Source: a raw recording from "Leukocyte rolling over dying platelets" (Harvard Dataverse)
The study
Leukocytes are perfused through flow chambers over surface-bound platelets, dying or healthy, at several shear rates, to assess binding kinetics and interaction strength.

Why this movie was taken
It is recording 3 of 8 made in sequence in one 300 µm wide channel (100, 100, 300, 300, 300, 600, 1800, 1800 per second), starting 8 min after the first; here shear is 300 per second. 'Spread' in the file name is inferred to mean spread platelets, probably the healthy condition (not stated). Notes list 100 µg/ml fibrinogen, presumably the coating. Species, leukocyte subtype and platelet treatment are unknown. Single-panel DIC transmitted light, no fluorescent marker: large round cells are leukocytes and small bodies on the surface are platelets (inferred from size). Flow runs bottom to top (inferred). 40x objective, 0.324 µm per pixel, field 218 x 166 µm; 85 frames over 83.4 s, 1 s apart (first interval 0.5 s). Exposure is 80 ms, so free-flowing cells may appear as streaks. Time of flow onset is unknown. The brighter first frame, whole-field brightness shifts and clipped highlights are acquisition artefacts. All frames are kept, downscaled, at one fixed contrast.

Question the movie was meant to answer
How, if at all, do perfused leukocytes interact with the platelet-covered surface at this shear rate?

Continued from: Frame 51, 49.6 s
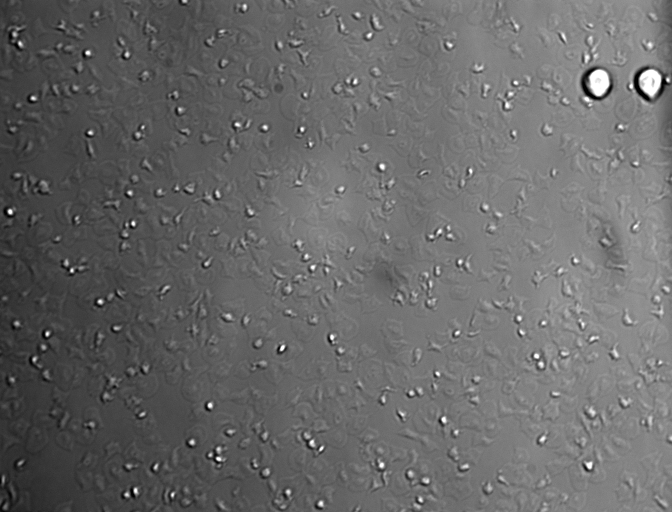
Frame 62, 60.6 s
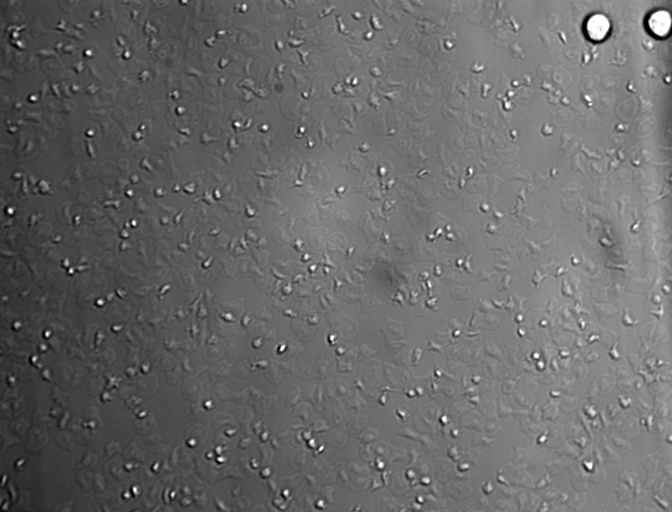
Both leukocytes pass through another reversible near-stall, then roll or creep onward as their hold weakens. From about 2 µm/s, each slows midway, the middle one to 0.3-0.5 and the lowest to 0.5-1 µm/s, and each then peaks at about 4 µm/s. The shared slowdown makes a small flow change hard to dismiss, but the lowest cell surges about 2 s before the middle one and has already dropped back to 1.6 µm/s when the middle one peaks, so separate bond failures probably contribute.

Shape again follows speed. The lowest cell rounds up early and regains its pointed rear during the stall, while the middle one tapers slightly, and both are round after moving off. This repeated cycle favours elastic stretching against rear bonds over a lasting uropod-like rear, although turning is not excluded. The cells also veer about 2 µm in opposite directions late on, and the lowest uncovers platelets that stay attached.

Flow-aligned streaks appear for single frames, some ending within the field, and share the slight tilt of the leukocytes' own paths. They are probably unbound cells, so cells keep arriving while none settles. Neither leukocyte firmly arrests or spreads.

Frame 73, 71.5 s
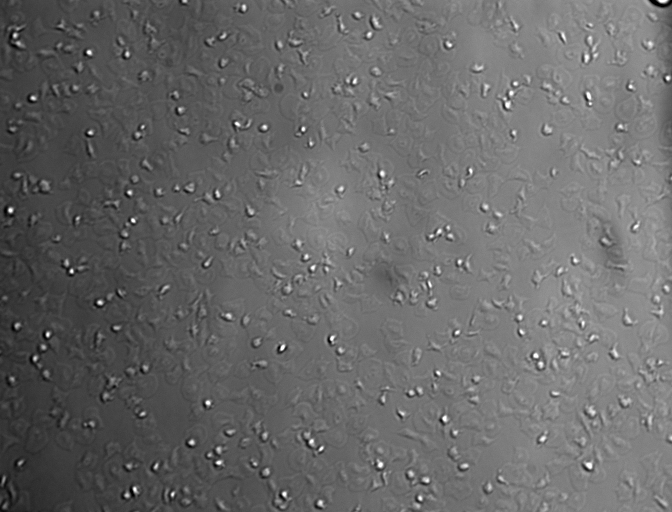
The last two leukocytes roll or creep out of view without ever arresting, and their speeds diverge again. The slightly trailing one keeps about 3.5 µm/s, overtakes its neighbour and has almost left within 4 s. The other drops from 1.6 to about 0.6 µm/s, recovers briefly to nearly 2, then slows through 1 to about 0.5 µm/s, with just its rear still visible at the end. Opposite trends in neighbouring cells mean that any shared flow change is only part of the story. They fit bonds thinning under one cell while accumulating or lasting longer under the other, probably selectin-type contacts, though no molecule is identified.

Platelets they covered are still attached, so the leukocyte-surface bonds failed before the platelets' own anchorage. One compact platelet that the middle cell had brushed swings about 10° toward the flow direction, so such platelets may be held at one end and still pivot or remodel.

Unbound cells keep crossing as faint flow-aligned streaks, yet no new leukocyte is seen settling on the empty carpet. All three tracked cells were already attached at the start, perhaps captured at lower shear, so this recording shows that rolling can be sustained at 300 per second, not that capture occurs readily.

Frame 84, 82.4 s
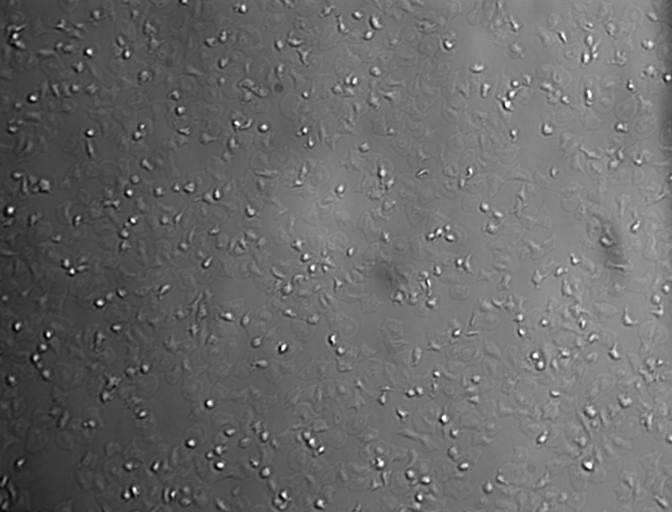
The last leukocyte leaves while still rolling or creeping: its trailing rim is almost out of view by 73.5 s and gone by 75.5 s. All three tracked cells therefore left the field without firm arrest, as expected if their bonds kept breaking and re-forming and integrins never locked them down.

For the final 7 s or so, the platelet surface stands alone, and no leukocyte settles on it. Faint streaks along the flow still cross it, so unbound cells are passing, although how many come near enough to the wall to touch it is unknown. Capture from flow is therefore rare here, because bonds form too slowly at 300 per second, few cells graze the surface, or both.

The platelets stay attached, so their adhesion outlasts that of the leukocytes, but they are not all static: one compact body turns a further 10° or so to lie along the flow while a narrow waist separates it from its base, and a few others slowly shift. Pivoting under drag or slow remodelling could do this. Faint rounded rims several micrometres across, probably thin lamellae, fill many spaces between the compact bodies. My earlier "gaps" may therefore often have been spread platelet, although exposed fibrinogen and the molecules that held the leukocytes remain unresolved.

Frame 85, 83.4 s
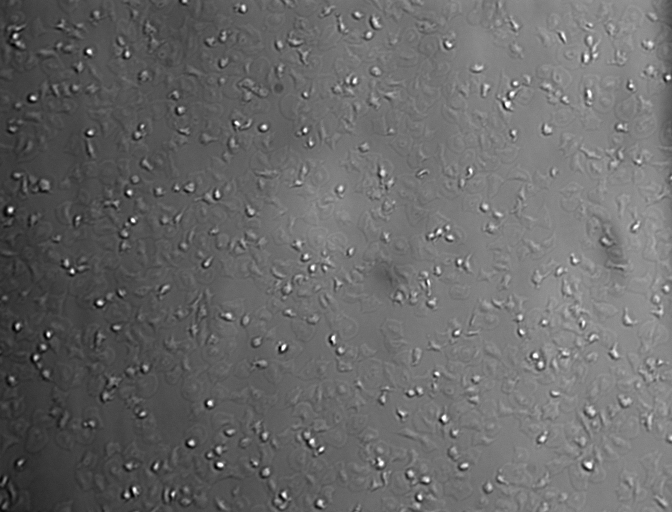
The platelet surface stays as it was: no leukocyte settles, and compact platelets, their fine processes and the faint lamella-like rims all keep their positions and shapes over this last second. Their slower pivoting or remodelling does not show on this timescale, and their own anchorage holds at 300 per second. Streaks along the flow show that unbound cells are still passing above or near the surface.

The recording ends with a partial answer to its question. Leukocytes already on this surface interacted with it through reversible bonds, creeping or rolling at roughly 0.2-8 µm/s with stalls and slips, and all three left without firm arrest. That fits fast selectin-type bonds without lasting integrin engagement, but no molecule was identified and rotation was never directly traced. Three cells, about 8 s of empty surface at the end and an unknown number of cells reaching the wall are too little to give a capture rate.

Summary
Leukocytes meet a carpet of surface-bound platelets, presumably on fibrinogen. Drag pulls each cell downstream, while bonds breaking at its rear and forming ahead keep it near the wall. At 0 s three leukocytes are already attached, and all creep or roll at roughly 0.2-8 µm/s, against about 1 mm/s expected for a free cell near the wall. The lowest surges at 7.9-9.9 s, the uppermost breaks from a near-stall at about 11-13 s and leaves by about 15 s, and the middle one jumps 6.5 µm at about 14 s. The other two nearly stall around 22-25 s, recover by 29 s, exchange the lead between 35 and 50 s, and slow and recover together at 50-61 s. Their average speeds differ, but from about 20 s their speeds rise and fall in the same direction in about three quarters of the seconds, so a small shared flow pulsation probably adds to separate bond failures. They leave by about 75 s without firm arrest or visible spreading. Unbound cells keep passing as streaks, but none settles before 83.4 s. The platelets remain attached, though some slowly shift.

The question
The movie answers it partly. At 300 per second, leukocytes already on the surface interact with it through reversible adhesion, as slow, uneven rolling or creeping with near-stalls and slips. Frames at 0, 7.9, 19.9 and 44.7 s show the continuing advance; 7.9-14.9 s show slips and recatches, and 24.8-28.8 s a reversible near-stall. No cell arrests firmly, whereas one leukocyte in the preceding 100 per second recording stays put for 2 min. Capture from flow is not shown: no passing cell attaches, but how many touch the wall is unknown. The interior pattern changes more the farther a cell travels in a second, and hardly changes in the arrested cell, which supports rolling; rotation was still never traced, so sliding remains possible. Selectin bonds are a reasonable guess: in other work, blocking P-selectin or PSGL-1 abolished neutrophil adhesion to platelets on fibrinogen (PMC12867151). Here neither the molecules nor the relative roles of platelets and fibrinogen are resolved. Three cells cannot give binding rates.

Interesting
1. Individual platelets may act as brakes. Several stalls ended as a cell uncovered a small platelet (12.9, 14.9, 34.8 s), suggesting clustered ligand, although bumps could also obstruct and shared flow pulses could trigger release. Confidence: moderate. Test: map stalls against P-selectin staining at higher frame rate with flow recorded, then block P-selectin or PSGL-1.

2. The leukocyte rear repeatedly tapers during slow phases and rounds on release (16.9-28.8, 49.6-60.6 s). The lowest cell stayed pointed from about 16 to 25 s over 9 µm, more than 100° of slip-free turning, so the taper must keep re-forming at the rear. Elastic stretching against renewed bonds fits, with a uropod-like rear as the alternative. At 1800 per second in the same channel most leukocytes are pear-shaped and one trails a tail over 20 µm long; elsewhere, breaking one load-bearing tether makes a rolling neutrophil jump forward (PMC4928115). Confidence: moderate to high for the pattern, low to moderate for the cause. Test: fast membrane imaging, flow stops, and myosin inhibition.

3. Some compact platelets are not fully fixed. One brushed by the middle cell swings from nearly 30° off the flow axis to almost parallel between about 59 and 80 s, and roughly one in six compact bodies shifts by more than 0.6 µm or changes outline over the recording, which qualifies my "anchored". They may pivot on small contacts or slowly remodel. Confidence: moderate. Test: track them with and without flow, with αIIbβ3 or actin inhibited.

